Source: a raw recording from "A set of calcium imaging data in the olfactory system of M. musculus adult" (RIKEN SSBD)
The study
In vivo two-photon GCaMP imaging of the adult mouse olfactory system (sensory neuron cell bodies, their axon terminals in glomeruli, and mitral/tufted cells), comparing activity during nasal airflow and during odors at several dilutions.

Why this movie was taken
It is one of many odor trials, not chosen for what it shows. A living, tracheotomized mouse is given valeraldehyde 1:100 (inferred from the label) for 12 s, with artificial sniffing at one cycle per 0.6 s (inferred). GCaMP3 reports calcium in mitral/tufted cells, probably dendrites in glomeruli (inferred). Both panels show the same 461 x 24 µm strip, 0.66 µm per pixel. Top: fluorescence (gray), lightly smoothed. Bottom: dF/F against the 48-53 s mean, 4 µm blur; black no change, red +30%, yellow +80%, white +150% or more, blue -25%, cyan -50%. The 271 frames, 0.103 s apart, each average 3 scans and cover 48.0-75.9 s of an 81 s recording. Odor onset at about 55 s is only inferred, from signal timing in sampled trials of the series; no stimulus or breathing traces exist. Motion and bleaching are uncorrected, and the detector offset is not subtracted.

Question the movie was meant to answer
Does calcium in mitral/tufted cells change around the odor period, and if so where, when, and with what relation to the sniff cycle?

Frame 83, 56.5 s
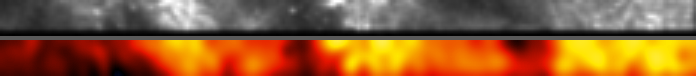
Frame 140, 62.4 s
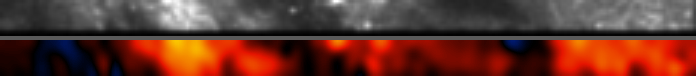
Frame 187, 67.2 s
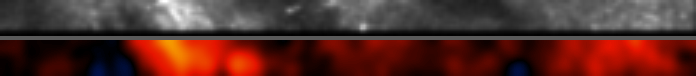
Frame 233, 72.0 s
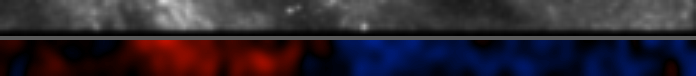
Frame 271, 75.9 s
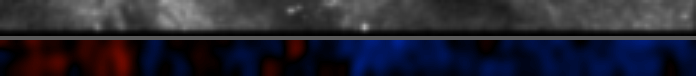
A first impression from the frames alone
One probable tuft rebounds at odor offset at least as strongly as at onset while its neighbours fall silent. Seen: after the last leading and far-end volleys near 66.9 s, the brightest territory climbs from 67.5 s to about +80-85% by 67.9-68.5 s. That exceeds its adapted odor level and roughly matches or passes its first response. It then fades in crests about 0.6 s apart and reaches baseline near 75 s. Established: offset responses and glutamate outlasting odor are reported in the bulb. Inference: recovery from receptor saturation or from depolarization block of sensory terminals as the concentration falls, release from lateral inhibition, or lingering odor that still drives a high-affinity receptor. The rise precedes the sideways slip at 68.2 s, and the neighbours do not share it.

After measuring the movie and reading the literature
One glomerulus keeps responding after the smell stops
In four of four repeat trials of one field in a mouse's olfactory bulb, one small territory brightens again when a 12-second smell ends and stays active for about four to eight seconds, with its sniff-by-sniff crests arriving later than before, while neighbouring territories fall below their starting level.

A glomerulus is where sensory axons carrying one receptor type meet the dendrites of mitral and tufted cells. Several glomerulus-like territories in this strip respond to valeraldehyde in step with artificial sniffs. The first reader saw one of them brighten again as odor ended near 67 s, while the others fell silent.

What counts against the finding comes first. The rebound matches or passes onset in only 2 of 4 trials (ratios 0.51, 1.79, 1.18, 0.56 for trials 11, 12, 13, 15), and those two are the ones with visible motion. In the two steady trials it is about half of onset. The proposed causes cannot be tested: there is no odor sensor, weaker dilution, sensory-terminal movie or drug.

The core holds in 4 of 4 trials. Activity after offset exceeds the late-odor level by 1.29 to 1.85 times in the bright territory and 1.26 to 1.98 times in the patch beyond it. In the main movie the bright territory goes from +47% to +86%, most of the rise coming before the sideways slip. The leading neighbour is below baseline by about 67.7 s in every trial, whereas quiet regions are not, so simple bleaching does not explain it.

One feature was not in the first reading. The rebound stays locked to the sniff cycle, but crests arrive 0.14-0.21 s later than during odor in 4 of 4 trials. Changing the assumed sniff period or using only late odor as reference gives 0.10-0.24 s; the leading neighbour shifts 0.02-0.08 s, so a small part is shared. Subtracting light from surrounding or leading regions leaves 0.12-0.22 s. Maps at onset and after offset correlate at 0.80-0.96. Averaging three scans per frame and cutting the excerpt could not produce a selective change at offset; a focus change could alter its size in the moving trials.

My preferred account is inference at about 45%: residual odor drives a sensitive receptor as concentration falls, after saturation or inhibition limited it at full strength. Mitral/tufted glomeruli that respond less at higher concentration are common (PMC11908152). Higher concentration shortens mitral latency, but by only about 18 ms in PMC6306510, which counts against concentration alone. Release from neighbours' inhibition is the main rival.

Offset responses are known; the nearest paper opened, PMC6768483, reports selective post-odor glomeruli in sensory input. What may be new is the later sniff phase in a glomerulus already active during odor. This rests on one territory with its patch, in one field, in four trials, and the source paper was not read. The decisive test is this field's dilution series with an odor sensor running.

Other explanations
Release from lateral inhibition when driven neighbours stop (about 28%). For: T rises as neighbours fall at 67.5-67.8 s. Against: T needs continuing excitation for 4-8 s. Needs receptor block or local inhibition block; not run.

Mitral off-response, afterdischarge or a different cell set (about 14%). For: mitral off-responses are known; the later phase could mean other cells. Against: same map, sniff locking persists.

Concentration or flow pulse at valve closing (about 8%). Against: neighbours show no pulse. A weak pulse seen only by T cannot be excluded without an odor sensor.

Motion or focus (about 5% as the cause of the effect; a serious rival for its size). Against as cause: trials 11 and 15 move by at most 1 display pixel and show it. For size: T's cycle mean correlates with shift during odor at r = -0.86 in trial 12, but also -0.79 and -0.68 in the steady trials, where shift is at most 1 pixel and may itself be driven by brightness, and +0.29 in trial 13. The correlation is therefore weak evidence.

Slow GCaMP3 decay: rejected; T rises after offset while neighbours decay within about 0.8 s.

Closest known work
Nearest: PMC6768483 (passages opened). Mouse glomerular input; at 0.1% odor 50.6% of lateral-bulb glomeruli responded more to removal than to onset, 9.6% at 1%; the paper tests vacuum pressure as a cause. Same: selective post-odor glomeruli. Left as new here: mitral/tufted signal, a glomerulus also excited during odor, and later sniff phase after offset.

PMC4219419 (passages): occasional mitral off-responses, none in tufted cells. Cell bodies, no sniff phase.

PMC8059884 (passages): glutamate onto mitral/tufted dendrites can return slowly after offset. No rise above odor level in passages read.

PMC3578271 (passages): OFF and rebound responses in juxtaglomerular interneurons.

PMC11908152 (passages): nearly half of mitral/tufted glomeruli rise then fall with concentration. Suggests a rebound as concentration drops; no offset result in passages read.

PMC3610170 (passages): apparent offset responses from sniff bursts in awake mice; here the cycle stays near 0.6 s.

PMC6306510 (passages): higher concentration shortens mitral latency by about 18 ms. No offset test seen.

Also opened, no offset match in passages: PMC5890244, PMC4585128, PMC6597857, PMC7073388, PMC8127944, PMC7335155, PMC9352350.

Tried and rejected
- Lateral motion as sole cause: rejected (motion-following box, pre-slip rise in trial 13, steady trials 11 and 15).
- Bleaching as the neighbours' dip: gap and left boxes stay at or above zero.
- Duplicate frames: none. Clipping: limited.
- Wrong sniff period as the phase shift: periods 0.600-0.603 s leave 0.10-0.24 s.
- Bleed-through as phase shift or rebound: subtraction leaves both; explaining the shift would need a negative leading contribution (-1.36, -1.67, -2.27 in trials 11-13; trial 15 value cut off).
- Subtracting background raises post/onset ratios (up to 1.28 in trial 11 and 1.19 in trial 15 with 0.5x leading signal), but that weight is arbitrary, so I do not use it to rescue the onset claim.
- Averaging: each frame is the mean of 3 scans, giving 5.8 frames per sniff. This limits timing detail but is the same before and after offset. The 48.0-75.9 s excerpt and dF/F display cannot create a selective rise in the gray data.
- Single optical plane: out-of-plane shift cannot be excluded for rebound size in trials 12 and 13.
- Permutation treats successive cycles as independent, which is generous; agreement in 4 of 4 trials is the stronger support.
- First registration attempt failed and was replaced. Source paper not found in ten searches.

